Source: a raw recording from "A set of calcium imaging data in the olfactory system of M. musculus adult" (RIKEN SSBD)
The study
The authors use in vivo two-photon GCaMP imaging at several levels of the adult mouse olfactory system, comparing activity during nasal airflow and during odors at several dilutions. Many recordings are narrow strips scanned at about 28 Hz to follow single sniff cycles.

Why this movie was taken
It is one trial of a concentration series that includes valeraldehyde, benzaldehyde and blank trials. A living, tracheotomized mouse receives valeraldehyde 1:100 (inferred from the file label) under artificial sniffing, one cycle per 0.6 s (inferred). GCaMP3 reports calcium in olfactory bulb mitral/tufted cells (dendrites in glomeruli, inferred). Both panels show the same 509 x 24 µm strip, 0.66 µm per pixel, enlarged 3x. Top: gray fluorescence, fixed contrast, lightly smoothed. Bottom: dF/F against the 48-53 s mean, 4 µm blur, detector offset not subtracted; black no change, red +30%, yellow +80%, white +150% or more, blue -25%, cyan -50%. 207 frames, 0.106 s apart, each averaging 3 scans, cover 48.0-69.8 s of a 73 s recording. Stimulus times are not recorded; onset near 55 s is inferred from other sampled trials in the series, and offset is unknown. No motion or bleaching correction.

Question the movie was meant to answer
Does calcium signal change along the strip around the odor period, and if so where, when and in which direction?

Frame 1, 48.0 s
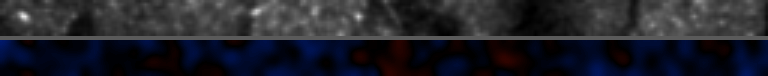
Mitral and tufted cells are the output neurons of the olfactory bulb, and this strip probably crosses their apical dendritic tufts in several neighbouring glomeruli. Each glomerulus gathers axons from sensory neurons expressing one odorant receptor. These axons release glutamate onto the tufts, depolarization lets calcium in, and GCaMP3 brightens. Periglomerular and other local interneurons can inhibit the same cells, so an odor may raise calcium in some glomeruli and lower it in others. Because the tracheotomy separates breathing from nasal airflow, artificial sniffing sets the rhythm of sensory input, and airflow alone can drive some receptor neurons mechanically. The trial asks which glomeruli valeraldehyde recruits or suppresses on top of that drive.

For now the bulb is in its pre-odor state, presumably with sniffing under way. Finely textured, GCaMP3-bright neuropil is broken by dark gaps, likely vessels or unlabelled cells between glomeruli, and a few bright spots may be thick dendrites or small somata. Calcium is close to its baseline mean: much of the strip sits slightly below it, with weak positive patches mostly near the dim gaps, where noise inflates dF/F. The slight deficit could be a low point in the sniff cycle, but one frame cannot show that. No glomerulus stands out as active.

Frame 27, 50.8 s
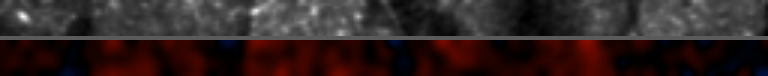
The mitral/tufted tufts are following the artificial sniff, and no lasting response has begun. Calcium in the bright central neuropil rises and falls about every 0.6 s, by roughly 10% either side of its mean. It peaks near 48.4, 49.1, 49.6, 50.2 and 50.9 s and is low in between, for example at 48.7, 49.4 and 50.5 s. The slight deficit at 48.0 s was therefore one phase of this rhythm.

The glomeruli share the beat but not its strength or exact timing. The tufts beside the left-end glomerulus swing by about 6%, the glomerulus before the narrow dark gap by about 5%, and the left-end one by under 3%. The left-end and pre-gap glomeruli lead the centre by a little under 0.1 s. The patch beyond the gap is weak and irregular, and at 49.0 s it sits below its mean while the centre is above. Such differences argue against laser drift and fit receptor neurons driven by airflow to different degrees. Slight tissue movement could contribute to the smallest swings.

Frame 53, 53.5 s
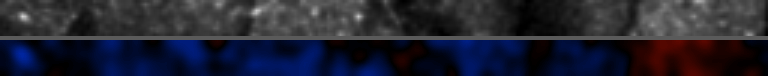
The mitral/tufted cells are still in their pre-odor sniff rhythm, and no region has left it. The central neuropil keeps its 0.6 s swing of about 10% around rest, with lows near 51.7, 52.3, 52.9 and 53.5 s and highs near 52.0, 52.6 and 53.3 s. The tufts just before it rise on the same beats, most at 52.0 and 52.6 s. The dip at 53.5 s is one of these ordinary troughs, so it is not evidence of odor inhibition.

The patch beyond the narrow dark gap is not reversed but late and irregular. Its calcium is still falling from a high of about +11% when the centre has already reached its low at 51.7 s, and it again falls late at 53.5 s. On average its sniff-linked rise trails the centre by only about 0.05 s, and half of its fluctuation is slower than the sniff. Weak airflow drive mixed with slower spontaneous activity or breathing-related movement would look like this.

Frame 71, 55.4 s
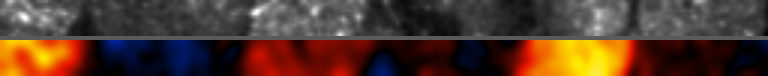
Two glomeruli have abruptly been recruited, probably by the first odor-laden sniff, and the one just before the narrow dark gap moves first. Its mitral/tufted tufts are already up about 30% at 55.3 s, when the left-end glomerulus has gained only 8%. By 55.4 s they stand at roughly +75% and +55%. Both rises stop sharply at glomerular borders, and tissue landmarks stay in place, so strong receptor-neuron input to particular glomeruli fits better than movement. Calcium beyond the gap stays near baseline, while the tufts next to the left-end glomerulus dip only within their usual range, so inhibition is not established.

Until then the central neuropil keeps its 0.6 s airflow rhythm. It falls on time to slightly below rest at 55.3 s, then climbs to about +16% at 55.4 s, as high as an ordinary sniff peak but early for one, perhaps the start of an odor response. The two recruited glomeruli had shown little airflow modulation, under 3% and about 5%.

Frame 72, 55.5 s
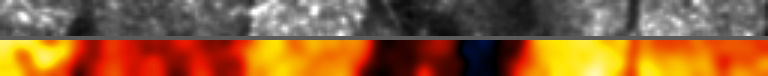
The odor response has spread within about 0.1 s from two glomeruli to most of the strip, so mitral/tufted cells here are recruited in sequence. Tufts beyond the narrow dark gap jump from baseline to roughly +50-60%, the central neuropil climbs from its weak rise to about +60%, and the tufts beside the left-end glomerulus reverse from a slight dip to about +25%. The first two glomeruli still lead: the one before the gap reaches about +90%, and the left-end one about +75%, with neither yet slowing clearly.

In other work, stronger receptor input drives glomeruli earlier within a sniff, which could explain this order, though local inhibition could also delay some. In the ninefold weaker valeraldehyde trial of this series the same two glomeruli lead, and the last one waits until the following sniff, as expected if its receptor is less sensitive. The dim zone between the centre and the pre-gap glomerulus stays near baseline, arguing against a field-wide brightness artifact, though unsubtracted offset would shrink its dF/F. The central rise at 55.4 s now looks like an early odor response, and the neighbouring dip was not sustained inhibition.

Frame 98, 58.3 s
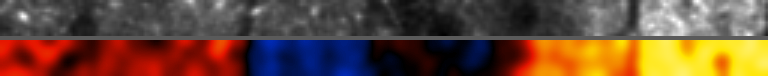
The mitral/tufted cells have passed a shared peak, and their glomeruli now follow different time courses. The pre-gap glomerulus peaks near +110% at 55.8 s and the left-end one near +95% at 55.9 s. The tufts beside it (about +80%) and the last glomerulus (about +130%) follow at 56.0 s. The last stays near +90-110% through 58.3 s. Its late start and high peak need not contradict a sensitivity order: in the ninefold weaker trial it is late and weak, while the left-end glomerulus responds more strongly than here, so the sensitive glomeruli may be limited by saturation, inhibition or fast adaptation.

The central neuropil loses height with every sniff, its successive peaks falling from about +75% to +40%, +20% and +10%, with troughs below rest from 57.6 s. At 58.3 s it is about 10% low, no deeper than a pre-odor trough. The left-end glomerulus and its neighbour fade in steps to about +20%, while the pre-gap glomerulus still pulses between roughly +50% and +60%.

Such sharply bordered differences argue against bleaching or one shared sensor decay. Receptor adaptation or growing local inhibition could end the central excitation.

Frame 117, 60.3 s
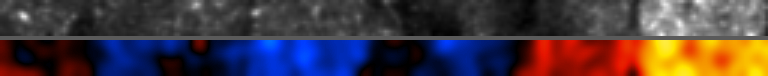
The mitral/tufted cells are losing excitation one glomerulus at a time, while the central ones settle below their resting calcium and stop following the sniff. The central neuropil is about 4% low at 58.5 s and deepens to 20-24% below rest by 60.0 s, and its sniff swing shrinks from about 5% to under 3%. The tufts beside the left-end glomerulus follow later, crossing baseline near 59.3 s and reaching about -7% at 60.0 s, also with their rhythm fading. The left-end glomerulus is almost back to rest.

Local interneuron inhibition could produce such a sharply bordered dip, but the fading airflow swing fits lost receptor input at least as well. In other work, mitral/tufted calcium suppression was nearly always accompanied by reduced glutamate signal in the same glomerulus (PMC8059884), whether from adapted receptor neurons or presynaptic inhibition.

The pre-gap glomerulus still pulses with each sniff while it declines, its peaks falling from about +60% to +40% and its troughs to about +20%. The last glomerulus pulses too, from peaks near +100% to about +80%. This staggered decay does not reveal when the odor ended.

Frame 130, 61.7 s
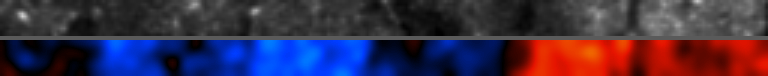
The last glomerulus, the strongest and most persistent responder, now loses most of its drive. Its mitral/tufted tufts pulse between about +60% and +80% until 61.2 s, then fall to roughly +50% at 61.4 s and only about +20% at 61.7 s, without the next sniff pulse. After the earlier slow decline, such a steep drop suggests that input stopped rather than gradually adapted: GCaMP3 clears over a few hundred milliseconds, so the fall may be close to the sensor's own decay. Odor offset is the likeliest explanation. In the weaker valeraldehyde and the benzaldehyde trials of this series, glomeruli that are still active also drop at about 61-61.5 s, and the small rise in the blank trial ends then too.

The neighbouring pre-gap glomerulus does the opposite, falling to about +12% near 60.9 s and rising to about +35% at 61.7 s. Tissue landmarks stay in place, so a shared focus shift is unlikely. Release from lateral inhibition is possible, but so far this could also be one large sniff peak.

The central neuropil stays 20-27% below rest with almost no sniff swing, so its suppression outlasts the last glomerulus's fall so far. The left-end glomerulus is essentially at rest.

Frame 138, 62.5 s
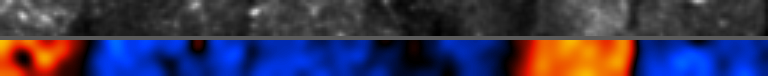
The left-end glomerulus, which had returned to rest, is abruptly re-excited, while the last glomerulus drops below its baseline. Between 62.2 and 62.4 s the left-end mitral/tufted tufts jump to roughly +35-50%, except at one bright spot that barely passes baseline. The rise is still there at 62.5 s, stops at the glomerular border and leaves landmarks in place, so a new burst of input fits better than movement. The suppressed central neuropil lifts in the same 0.1 s, from about -26% to -18%, which suggests that one sniff drives both. Calcium in the last glomerulus crosses baseline by 61.9 s and is about 20% low by 62.5 s.

The pre-gap glomerulus climbs to about +45-55% and stays high for longer than a sniff cycle, so its 61.7 s rise was not just a sniff peak. The two first-recruited glomeruli are thus the ones now rising. If odor is clearing after an offset near 61 s, their perhaps more sensitive receptor neurons could be recovering from depolarization block or presynaptic inhibition; disinhibition is an alternative. In other work, some mitral/tufted cells respond specifically when odor concentration drops (PMC6397952).

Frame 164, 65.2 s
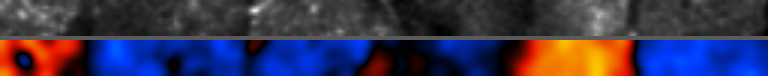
The bulb has settled into a split state in which two glomeruli fire a fresh calcium pulse with every sniff while others stay below rest. The left-end glomerulus pulses every 0.6 s between about +10-20% and +45-55%, and the pre-gap one between about +35% and +60-67%, both peaking at 63.0, 63.6, 64.2 and 64.8 s. Nearly three seconds of repeated excitation makes a single rebound burst unlikely. Residual odor carried by each sniff fits well, since neither glomerulus swung more than about 5% before odor and the blank trial shows no such pulses.

The central neuropil regains the rhythm it had lost. It rises on the same beats, first to about -9% at 63.0 s, then to rest at 64.2 and 64.8 s, and falls back to about -15 to -20% between. The rise covers the whole neuropil and not just its bright spots, so airflow or odor input is probably returning, with movement at most a small part.

The tufts beside the left-end glomerulus stay about 17% below rest and the last glomerulus about 21%, with almost no sniff swing. Their steadiness argues against a strip-wide brightness change and is compatible with lost input or firm inhibition.

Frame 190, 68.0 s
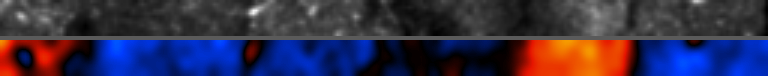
The split state persists, with the left-end and pre-gap glomeruli still pulsing at each sniff. The pre-gap peaks hold near +70% with troughs near +40%, while the left-end peaks slip from about +50% at 66.0 s to +35% at 67.8 s, with troughs near +10-20%. The beat stays close to 0.6 s in both. Their swing of about 16% either side of the mean is several times what airflow alone produced before odor, so residual valeraldehyde carried by each sniff is a plausible source. Its waning, or adaptation of the receptor neurons, could explain why only the left-end pulses shrink.

The central neuropil rises to within a few percent of rest on every beat and falls to about -15% between. Its swing, about 7%, is close to its pre-odor 10% but rides on a lower level. That fits nearly normal airflow input arriving at cells whose resting calcium is still depressed, by inhibition or by reduced background release from receptor axons.

The tufts beside the left-end glomerulus and the last glomerulus stay about 16-22% below rest. They show almost none of the 4-6% sniff swing they had before odor, so lost receptor input is a likely part of their suppression.

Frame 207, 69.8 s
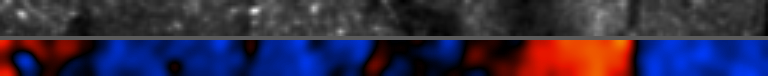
Each artificial sniff is probably still exciting the mitral/tufted cells that remain active, about 14 s after the first response. The pre-gap and left-end glomeruli peak together near 68.4, 69.0 and 69.6 s and weaken between, close to the inferred 0.6 s cycle. The pre-gap peaks stay near +70% with troughs near +40%, while the left-end peaks shrink from about +30% to +23% and its troughs almost reach rest, so its drive is waning. Residual odor remains plausible, since the blank trial shows no comparable pulses.

The central neuropil rises to rest on the same beats and returns to about -15%. Its spots sharpen at the peaks, but the rise spreads through the whole neuropil, so calcium rather than movement is probably the main cause.

The suppressed neighbours have begun to recover. The tufts beside the left-end glomerulus rise from about -17% to peaks of -11%, -9% and -7%, on the same sniff beats. The last glomerulus lifts from about -20% to -12% before dipping again at the end. Suppression and the lost sniff response thus lift together, as expected if receptor input is returning, though fading inhibition would also do this. Widespread excitation has become a glomerulus-specific pattern that is still unresolved when the movie ends.

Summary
Mitral and tufted cells receive odor input in glomeruli, each fed by one receptor type, and local interneurons can restrain them. In this strip, GCaMP3 reports calcium probably in their apical tufts. From 48 to 55 s the cells follow a 0.6 s airflow rhythm, strongest in the central neuropil at about 10% either side of rest. The pre-gap glomerulus responds first at 55.3 s, and by 55.4 s it and the left-end one reach about +75% and +55%. By 55.5 s most of the strip has joined, and the last glomerulus peaks near +130% at 56.0 s. The central neuropil then loses excitation and its sniff rhythm and lies 20-25% below rest by 60.0 s. The last glomerulus stays strongly active until about 61.2 s, then collapses to 20% below rest. Meanwhile the pre-gap glomerulus strengthens and the left-end one is re-excited at 62.4 s. Both then pulse with every sniff until 69.8 s. The centre pulses too, from a lower level, and the other suppressed regions begin to recover after about 68 s.

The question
Yes: calcium changes along the strip, in both directions. Near-rest activity at 48.0 s gives way to sharply bordered increases from 55.3 s in the pre-gap and left-end glomeruli, then across most of the strip. At 60.3 s the last glomerulus is still strongly excited while the centre is suppressed. By 62.5 s the last glomerulus is suppressed and the left-end one active again, a split still present, though softening, at 69.8 s. In the blank trial of the series, glomeruli rise no more than about 30% between roughly 55.5 and 61.5 s and show no lasting suppression, so the large responses depend on odor. The end of that small rise, and matching drops in other odor trials, suggest an odor offset near 61 s, though it was not recorded. Cause is answered only partly. Uncorrected detector offset makes amplitudes approximate, tissue drift of about 1 µm is small beside the main changes, and inhibition cannot be separated from lost input.

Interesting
1. The two earliest glomeruli are re-excited or strengthened around 61.7-62.5 s, as the last one collapses. Sensitive receptor neurons might be recovering from depolarization block as odor clears, or inhibition might be lifting. In the ninefold weaker trial the left-end and central regions respond more strongly and stay excited until about 61 s, which fits a high-concentration limit here. The timing is clear, the cause speculative. Recording odor concentration and imaging receptor axon terminals would help separate these.

2. The last glomerulus starts about 0.2 s after the first yet responds most strongly. In the ninefold weaker trial it lags by a full sniff and reaches only about +60%, so lower receptor sensitivity is a good explanation for its late start. I am fairly confident of the order, though each dilution rests on one trial. Repeats at full scan rate, with and without GABA receptor blockers, would test it.

3. The central neuropil goes from excitation to lasting suppression, loses its sniff rhythm by about 60-62 s, then regains it from 62.4 s while still depressed. Lost and returning receptor input fits this well. In other work, suppressed mitral/tufted calcium was nearly always matched by reduced glutamate signal (PMC8059884). Confidence is moderate, because presynaptic or local inhibition could do the same. Imaging glutamate on the tufts and briefly stopping the airflow would test this.

